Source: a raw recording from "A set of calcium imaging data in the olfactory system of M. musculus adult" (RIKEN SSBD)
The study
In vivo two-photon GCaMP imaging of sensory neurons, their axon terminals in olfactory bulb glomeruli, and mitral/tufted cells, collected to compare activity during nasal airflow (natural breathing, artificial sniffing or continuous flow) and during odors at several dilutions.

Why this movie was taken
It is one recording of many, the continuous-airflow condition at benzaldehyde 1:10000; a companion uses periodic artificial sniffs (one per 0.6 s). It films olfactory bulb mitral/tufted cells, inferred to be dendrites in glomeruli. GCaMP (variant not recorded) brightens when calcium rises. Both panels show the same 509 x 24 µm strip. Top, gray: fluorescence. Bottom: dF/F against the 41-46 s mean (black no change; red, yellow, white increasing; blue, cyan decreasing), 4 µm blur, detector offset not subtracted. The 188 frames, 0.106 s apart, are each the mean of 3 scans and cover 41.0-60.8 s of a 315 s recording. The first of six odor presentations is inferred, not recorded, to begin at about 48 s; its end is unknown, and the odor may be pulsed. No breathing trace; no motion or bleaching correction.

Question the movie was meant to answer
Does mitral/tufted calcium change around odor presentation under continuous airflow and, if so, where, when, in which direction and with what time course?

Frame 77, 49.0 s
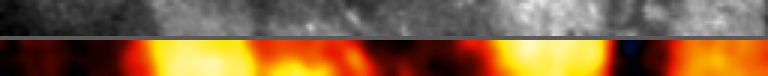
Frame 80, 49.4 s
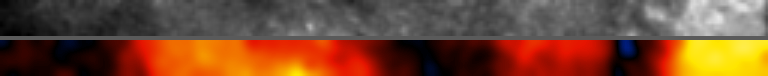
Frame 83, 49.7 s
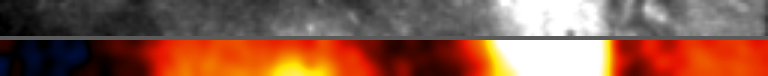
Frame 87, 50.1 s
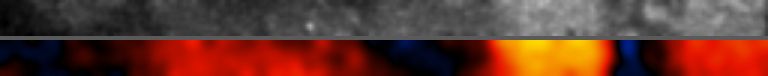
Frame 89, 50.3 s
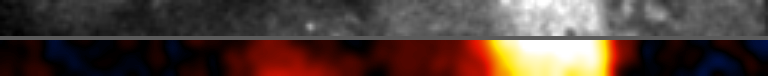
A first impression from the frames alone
Repeated bursts about 0.64 s apart under continuous airflow. Seen: the right-central tuft switches on near 48.9-49.0, 49.6 and 50.2 s, two intervals of about 0.64 s. The left and right-edge tufts also repeat once at similar spacing. The strip shows no comparable strong rhythm before odor. Known: sniffing normally imposes rhythm on sensory input, and external tufted cells can burst intrinsically. Inference: either the odor was pulsed, residual airflow cycles drove it, or a steady odor engaged an intrinsic glomerular oscillator. The last would be the most novel, but the similarity to the companion's 0.6 s sniff cycle makes a delivery cause at least as likely.

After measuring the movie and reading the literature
Smell-evoked bursts repeat without artificial sniffs
In one smell presentation under airflow labelled as steady, four patches of a mouse's smell centre each flashed two or three times about 0.6-0.8 seconds apart, but the recording cannot show whether the smell arrived in pulses or the brain made the bursts.

The tests that would settle the cause could not be run: there are no valve, flow, odor-concentration or breathing logs, no sensory-axon movie under the same flow, and no access to presentations 2-6.

What is seen: in one benzaldehyde presentation under airflow labelled continuous, 4 of 4 responding tufts of presumed mitral/tufted dendrites burst repeatedly. The right-central tuft fires three times; left, mid-left and right-edge tufts fire twice, except that 3 of 20 mid-left sub-blocks show three. Peaks are about +130% to over +360%. Motion is at most 0.2 native pixels, no frames repeat, and clipping is confined to frames 79 and 83-84. The excerpt shows one of six presentations, so repetition is unknown. Averaging three scans blurs onsets to about 0.1 s and blur merges neighbouring pixels, but neither creates bursts separated by deep troughs. The dF/F display was not used for measurement.

The reader's 0.64 s is six frames. Half-rise intervals are 0.586 and 0.614 s right-central, 0.664 mid-left, 0.663 right edge and 0.767 left; steepest-slope times agree. A common clock with fixed latencies gave so wide a range in 0 of 1428 simulated runs. Against tuft-specific timing, drive centroids differ by only about 0.11 s and in a different order. Only one tuft gives two intervals, so 'rhythm' is too strong.

In the periodic companion, a 0.60 s cycle explains 57-95% of pre-odor variance in 6 of 6 regions; here it explains 5-19%, with nothing significant after correction. Sensitivity is good only in the left and right-edge tufts; elsewhere 20-30% of the companion's rhythm could hide. Strong sniff cycling before odor is unlikely, but odor-only pulsing is not excluded.

Pulsed delivery (about 52%) fits the right-central match to 0.60 s, near-common first onsets and near shut-off between bursts. Circuit bursting to a steady step (about 36%) fits the wider spread of second onsets, 0.17 against 0.07 s in the companion, and the left tuft's undershoot. Burst counts agree between movies in the left tuft but not mid-left. The margin is small.

The nearest paper opened, PMC3027679, found no slow rhythm under continuous odorless flow in rats, like our pre-odor period. PMC3432043 states slow patterning was absent during continuous odor, which counts against a sustained intrinsic rhythm. What may be new is a brief burst train during odor under continuous flow. The probable source, Iwata and colleagues 2017, could not be opened, and its Figure 7/S7 may show it.

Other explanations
1) A steady odor step turned into two or three bursts by bulb circuitry (tufted bursting, inhibition, rebound): about 36%. For: onset intervals differ between tufts beyond sampling error, looser alignment than the clocked companion, end within about 1.5 s, undershoot to -28% in L (1 of 4 tufts clearly). Against: one presentation, one interval in 3 of 4 tufts, spacing close to the rig's sniff period, near shut-off between bursts, smaller tuft differences by centroid. No direct evidence of an intrinsic oscillator.
2) The animal's own breathing modulating nasal flow: about 8%. No significant pre-odor rhythm in the band after correction, but no breathing trace and weak limits in four regions.
3) Irregular odor arrival from flow effects or sensory-neuron dynamics: about 3%. Untested.
4) Imaging or display artefact creating the bursts: about 1%; contradicted by checks.

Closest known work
Nearest opened: PMC3027679 (passages): rat bulb with imposed nasal flow; continuous deodorized flow gave no slow LFP rhythm in 27 trials (Fig S2); cites Sobel and Tank 1993 for continuous mitral firing under continuous flow. Same: no slow rhythm under continuous flow without odor, as in our pre-odor period. Left as possibly new: brief bursts during odor under such flow, in mouse dendritic tufts.
PMC3432043 (passages): rat mitral/tufted slow oscillations; states slow patterning was not observed during continuous odor stimulation or without air stimulation. Differs: electrophysiology, breathing-driven; it weighs against a sustained intrinsic rhythm.
PMC13330860 (passages): human bulb; sniff onset elicits and aligns 2-8 Hz theta that organizes odor responses. Same general idea of an event-triggered rhythm without rapid sniffing. Differs: human field recordings, a sniff is present, and our 1.3-1.7 Hz spacing lies below its 2-8 Hz band.
PMC7378796 (passages): mouse GCaMP6f sniff-locking; calcium lags spikes by 75-100 ms. Differs: rhythmic breathing.
PMC3578271, PMC8059884 (search abstracts only; not opened).

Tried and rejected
Motion, duplicate frames and clipping as the cause. Strong pre-odor sniff cycling, with injection as sensitivity check. Sampling error plus fixed latencies as the cause of the 0.18 s onset-interval range (simulation). A strong claim of tuft-specific periods: dropped, because centroids show a smaller difference and a different order. Shared burst counts as strong evidence for delivery: downgraded, because ML differs between movies. Simple peak-finder onsets for the centre field and bright profiles treated as noise here. The companion E block list skips a small burst, so its 1.242 s interval was not used.

